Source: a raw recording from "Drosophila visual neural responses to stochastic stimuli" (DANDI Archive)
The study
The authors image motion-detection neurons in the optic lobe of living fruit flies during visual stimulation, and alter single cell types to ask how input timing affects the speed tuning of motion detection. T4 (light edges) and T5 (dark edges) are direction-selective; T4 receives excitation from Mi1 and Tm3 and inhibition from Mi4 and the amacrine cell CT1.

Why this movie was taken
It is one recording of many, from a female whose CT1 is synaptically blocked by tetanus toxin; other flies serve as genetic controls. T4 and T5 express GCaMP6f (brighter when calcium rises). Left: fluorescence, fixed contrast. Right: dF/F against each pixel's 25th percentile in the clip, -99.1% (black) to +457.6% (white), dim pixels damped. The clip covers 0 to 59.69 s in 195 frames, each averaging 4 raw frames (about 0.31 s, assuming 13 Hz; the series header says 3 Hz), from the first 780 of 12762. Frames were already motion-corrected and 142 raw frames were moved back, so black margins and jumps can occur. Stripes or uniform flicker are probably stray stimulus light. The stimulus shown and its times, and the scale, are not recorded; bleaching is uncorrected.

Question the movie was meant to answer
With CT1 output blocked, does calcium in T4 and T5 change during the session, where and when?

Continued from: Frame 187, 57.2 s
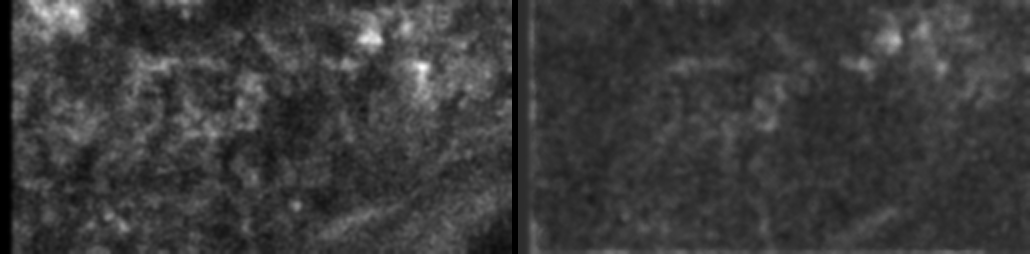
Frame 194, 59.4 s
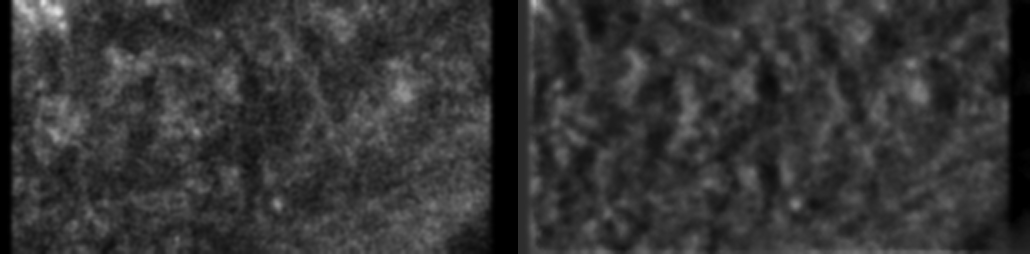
Excitation probably spreads from T4/T5 processes in the resting patch to a separate group across the neuropil, with a second or so of overlap. The patch's core grows into an intensely bright swelling with a stalk by 57.5 to 57.8 s, in fluorescence and more diffusely in dF/F, then fades and is nearly gone by 59.1 s. A thin process, already faint at 57.2 s, and a star-like branched arbor beside it strengthen from 57.5 s; the arbor peaks at 58.2 s and the thin process at 58.5 s, and both stay strong to 58.8 s. The arbor sits where the branched cluster lit up at 33.8 s. A faint link between the two at 58.5 s suggests parts of one cell, though this is a guess.

The opposite timing, with the indicator-rich cluster still bright, favours local calcium entry and clearance over wholesale refocus. The arbor's dimming at 59.1 s comes with general blur, but at 59.4 s the tissue is sharp, only displaced, which mottles dF/F, and thin process and arbor are down to about a fifth of their peaks. They have therefore probably recovered within about a second. Across the clip, T4/T5 activity without CT1 output is mostly local and intermittent, but only controls could show whether it is altered.

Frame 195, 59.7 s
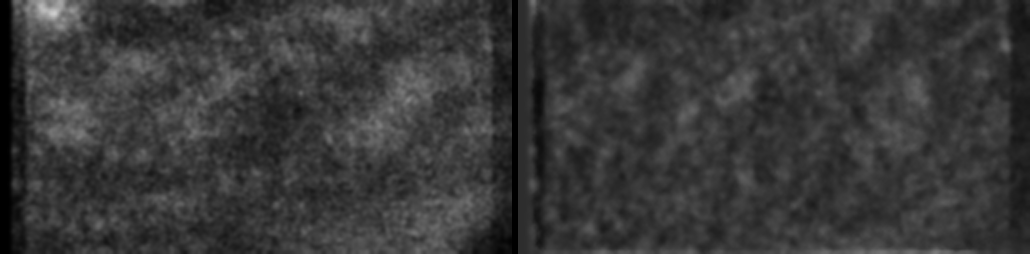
T4 and T5 show no clear new calcium event here; the clip ends with their processes apparently near the low-calcium reference. The mottled dF/F largely disappears while broad, indicator-rich patches remain in fluorescence, which supports my 59.4 s reading of misalignment rather than widespread excitation. The structures are smeared, and half-dim strips along both side margins suggest that this average mixes raw frames from different positions. The loss of the small bright spot in the lower neuropil is therefore probably blur or a change of plane, not one bouton falling silent.

The star-like arbor does not stand out either. It had already dropped to a small fraction of its peak at 59.4 s, so calcium clearance is the likely reason, although the smearing here could hide a weak remaining signal. The ending adds no sign of sustained T4/T5 overexcitation without CT1 output. Whether the earlier local bursts are larger, longer or differently timed than normal needs the stimulus record and control flies.

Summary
T4 and T5 compute the direction of moving light and dark edges. T4 compares Mi1 and Tm3 excitation with inhibition from Mi4 and CT1; here tetanus toxin should block CT1 release, leaving Mi4 intact. Over the minute, T4/T5 processes were mostly near their low-calcium reference, with brief, local rises, often staggered between neighbouring groups. The resting patch rose early and faded between 4.3 and 6 s. Edge processes, a compact cluster and an oblique band followed at 9.2 to 10.5 s, with edge flares until 16 s. Separate groups lit up in sequence at 20.0 to 21.5 s and were dark by 22.2 s. Others followed at 25.5 to 32.6 s, then a strong burst from 32.6 to 33.8 s, the oblique band at 34.5 s, a looped process in two waves at 42.2 to 45.8 s, a central stack peaking at 56.3 s, and a swelling then an arbor at 57 to 59 s. Several sites responded repeatedly. Excitation opening calcium channels, then clearance, would explain these. The dF/F panel is unreliable whenever tissue is displaced (0 to 5.8, 8.0 to 8.9, 10.5 to 12.0, 47.1 to 47.7 and 59.4 s), and half the field is missing at 33.2 s. Several patches bright at rest are probably indicator-rich rather than active.

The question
Yes, probably. Calcium rises locally and intermittently in the central neuropil, the resting patch and nearby edge processes, and the lower neuropil. The best evidence is at 9.5 to 10.5 s, 20.0 to 21.8 s, 32.6 to 32.9 s, 42.2 to 45.8 s and 55.7 to 58.8 s, when signals rose in place while landmarks held. A broad rise of about 1.4-fold, as near 4 s and at 34.2 s, could be calcium or a brighter plane; no sustained, widespread overexcitation appeared. A Mi1-driver and a Tm3-driver control fly also show sparse, local bursts in similar parts of the clip, near 11 to 13, 33 to 35, 45 to 47 and, at the end, 57 to 60 s. This suggests a shared stimulus schedule, and shows that such bursts do not need CT1 loss. The movie cannot separate T4 from T5, and matched flies and the stimulus record are needed to tell whether CT1 loss changes their size or timing.

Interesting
First, duration differed: the 20 s wave ended within about 2 s, whereas edge processes flared from about 9.5 to 16 s, with peaks near 12.8 and 14.5 s. Repeated input is the likely reason, drift a possible one. I am moderately sure. Repeated identical flashes with a calcium-insensitive red marker, in blocked and control flies, would test it.

Second, recruitment was staggered: edge processes, then a compact cluster, then an oblique band near 10 s; chain and edge, core, central stack, then a two-lobed process near 21 s. A feature crossing retinotopic columns could do this. Confidence is moderate; mapping receptive fields and reversing the motion should reverse the order.

Third, burst times in this fly resemble those of both controls (correlations about 0.7 and 0.5 after 6 s). I am moderately sure that a common stimulus drives them; aligning every fly to the stimulus record would tell, and would allow a fair test of CT1's role.

